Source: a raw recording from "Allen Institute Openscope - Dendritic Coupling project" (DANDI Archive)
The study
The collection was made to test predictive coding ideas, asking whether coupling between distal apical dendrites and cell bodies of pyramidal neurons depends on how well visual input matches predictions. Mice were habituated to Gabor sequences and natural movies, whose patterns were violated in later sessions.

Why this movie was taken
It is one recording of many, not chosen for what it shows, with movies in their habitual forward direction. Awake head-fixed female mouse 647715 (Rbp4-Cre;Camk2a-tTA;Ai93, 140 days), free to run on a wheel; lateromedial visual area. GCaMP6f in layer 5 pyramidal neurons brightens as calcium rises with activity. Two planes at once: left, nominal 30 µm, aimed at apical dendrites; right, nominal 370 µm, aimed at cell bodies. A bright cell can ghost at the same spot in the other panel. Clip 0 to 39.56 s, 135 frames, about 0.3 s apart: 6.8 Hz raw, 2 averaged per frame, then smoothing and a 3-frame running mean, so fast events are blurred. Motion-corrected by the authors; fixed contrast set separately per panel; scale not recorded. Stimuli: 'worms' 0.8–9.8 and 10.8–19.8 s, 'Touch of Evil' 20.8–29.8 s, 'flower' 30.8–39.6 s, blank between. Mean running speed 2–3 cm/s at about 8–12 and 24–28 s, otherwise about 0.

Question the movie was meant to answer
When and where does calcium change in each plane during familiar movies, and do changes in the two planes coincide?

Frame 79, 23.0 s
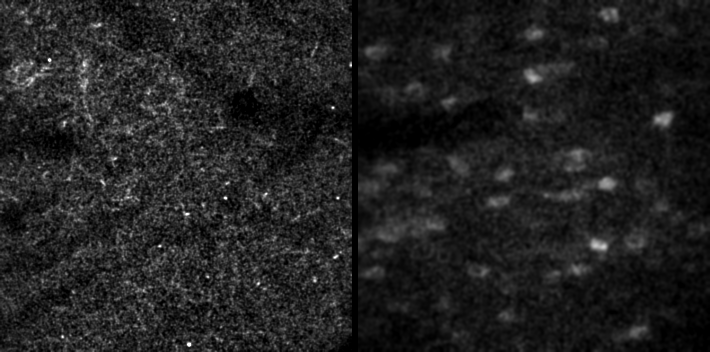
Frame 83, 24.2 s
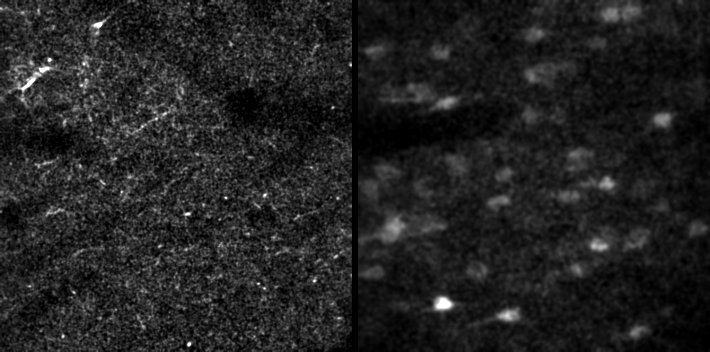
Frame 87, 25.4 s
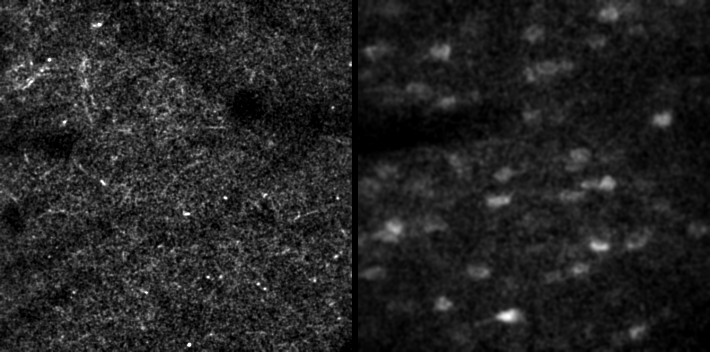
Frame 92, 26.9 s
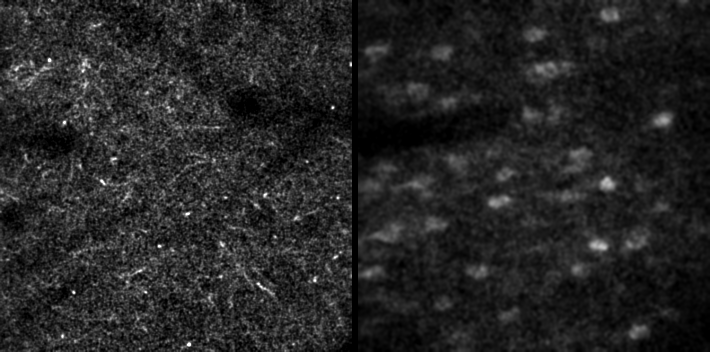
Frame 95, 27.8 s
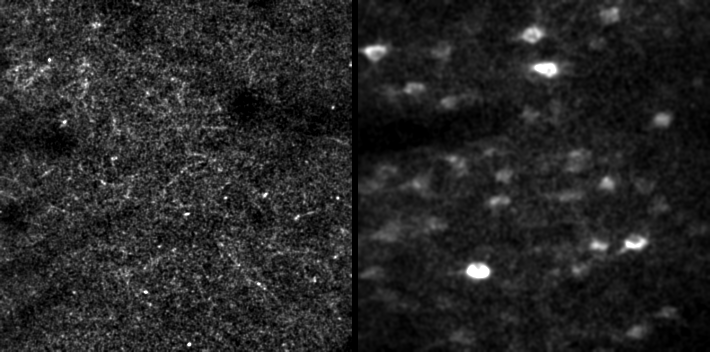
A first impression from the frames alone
A modestly active soma may be the overlooked parent of the thick tuft branches active at running onset. Seen: the vessel-side soma is bright at 24.2 and 24.8 s and dim by 25.4 s, as are the two thick tuft segments, and its lateral position lies near both. The brighter somata (lower-edge and patch cells) lie farther away and follow different time courses. Known: a layer 5 apical tuft usually lies roughly above its soma. Inference: this may be one soma-tuft pair, with a much stronger signal in the tuft than in the soma, though the panels have separate contrast and cannot be compared in absolute terms. If real, it gives a within-cell test of coupling that the population comparison cannot.

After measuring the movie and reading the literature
Soma and tuft flash together; pairing not established
One deep cell body beside a blood vessel and two thick dendrite pieces near the brain surface brightened together once, but other cell bodies matched nearly as well, and on another day the same cell body peaked 14 times with no detectable partner in the surface plane beyond its own optical ghost.

The decisive tests could not be run: no z-stack and no whole session were available. The one sensitive substitute came out against the pairing.

Layer 5 pyramidal cells send a trunk to the surface, where it opens into a tuft. The question is whether one cell body beside the deep vessel owns two thick tuft pieces that flashed at 24-25 s.

The coincidence is real, once. Soma, branch and triangular process each have one clear event, with half-rises within 0.06 s and half-falls within 0.14 s. In-plane motion was at most about 0.2 px and the tuft pieces leave no ghost below. Averaging over frames blurs onsets, so simultaneity means within about a frame or two.

Ownership does not follow. Of 59 picked deep spots, 5 were active in that window; the vessel-side soma is the best timed of them, and the nearest good match, which favours it. But the patch cell correlates slightly better over the clip (0.91 against 0.86), though 0.25 s later, and an upper-edge cell missed by that count fits the branch's rise equally well. All three pass the same shift test. A corner tuft segment shares the course, so the parent may lie outside the picture. A small soma rise near 28 s had no tuft counterpart. Most of the apparent excess of tuft over soma comes from display contrast: about 74 against 79-88 raw units, with tuft pixels partly clipped (inferred).

In two other sessions of this mouse the same soma is recognisable (registration r 0.90 and 0.88); 0 of 2 show the pairing. In rec_15984580 it peaked 14 times, and away from its own ghost no tuft partner exceeded chance (p=0.37; near the expected branch 0.50). An injected signal of 6 display units following the soma would have been found, while real tuft transients reach 87-125. In rec_15984508, two peaks gave p=0.04 near the branch, but lower-edge cells that are not candidates gave values as low, and the test is weak there. The branch was not relocated in either session, the tuft plane was nominally 10 um deeper, and rare coupling would escape this test, so the pairing is weakened, not refuted.

Running overlaps the event, yet the earlier running bin elicited nothing in these structures. Cause and mechanism are untested.

Paired recordings in reconstructed cells predict joint soma-tuft transients and frequent attenuation of somatic ones (PMC6974354). What is left as new is one unproven candidate pair. I put parentage at about 15%.

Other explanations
R1. Vessel-side soma is the parent (about 15%). For: nearest; only one of 5 active among 59 picked spots within 0.1 s. Against: a single event; comparable matches; 28 s soma rise without tuft; 14 peaks in rec_15984580 without a tuft partner. Softened by a 10 um deeper nominal tuft plane, an unlocated branch, and attenuation of about 40% of somatic events before the tuft. The injection test assumes that the tuft follows the soma in proportion, so rare coupling is not excluded.
R2. Patch cell (37,225) (about 10%). For: whole-clip r 0.91/0.85. Against: 0.25 s later, 149-212 px away.
R3. Upper-edge cell (273,12) (about 5%). For: half-rise 24.00 s, event r 0.94/0.95. Against: roughly 175-250 px lateral, overlaps a brighter cell.
R4. Parent out of plane or field, or another cell (about 67%). For: segments at the field edge; one plane samples few layer 5 cells. Against: no direct evidence.
R5. Crosstalk or motion (<3%). Segments leave no ghost; shifts 0.2 px or less. The soma's own spot in the tuft panel does rise weakly (14.7, noise 4.3), and its ghost is clear in rec_15984580 (r 0.79), but ghosts stay at the same spot. Axial motion was not measured.

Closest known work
Nearest: PMC6974354 (passages opened): sparsely labelled V1 layer 5 neurons, soma, trunk and tuft of the same cell; tuft branches of one neuron correlate at about 0.92; almost all tuft events are seen in the soma; about 40% of somatic events attenuate toward the tuft; locomotion does not change coupling. Same: a coincident soma-tuft transient is what it predicts. Differs: identity there was set by z-stack reconstruction and sparse labelling; here area LM, denser labelling, no stack, one event. It warns that dense labelling confounds correlation. Left as new: no biological result; only one unproven candidate pair in LM.
PMC10860604 and PMC10192216 (passages opened): predecessor OpenScope data, VisP somata and dendrites imaged in separate mice, unpaired.
PMC13537764 (passages opened): frontal L5 ET tufts and somata; hemi-trees of one neuron can be independent.
PMC7001879 (passages opened): Rbp4-Cre with viral GCaMP6f labelled about 45% of layer 5 neurons in barrel cortex.

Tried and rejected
Crosstalk of the tuft segments and in-plane motion: rejected; axial motion not measured. Running alone: not sufficient. Choosing a parent by correlation: three somata pass the same shift test. Choosing by timing: the two-frame averaging, 3-frame running mean and 0.3 s interval leave about one frame; unmixing the running mean puts the upper-edge cell (0.79, 1.59 at 24.2, 24.5 s) nearer the branch (0.76, 1.48) than the vessel-side soma (0.25, 1.96), with amplified noise. Following the branch across sessions: failed. A first cross-session trace run had a mask error and was discarded; a check replaces it. A check's 142 candidates include noise blobs; a check's stricter 59 replace them but still missed the upper-edge cell.
Processing: averaging cannot create the event, since separate structures with other courses pass through it, but it can make onsets up to about 0.3-0.6 s apart look simultaneous. Fixed separate contrast produced most of the apparent tuft-over-soma difference. The 39.6 s excerpt leaves only one event to correlate.

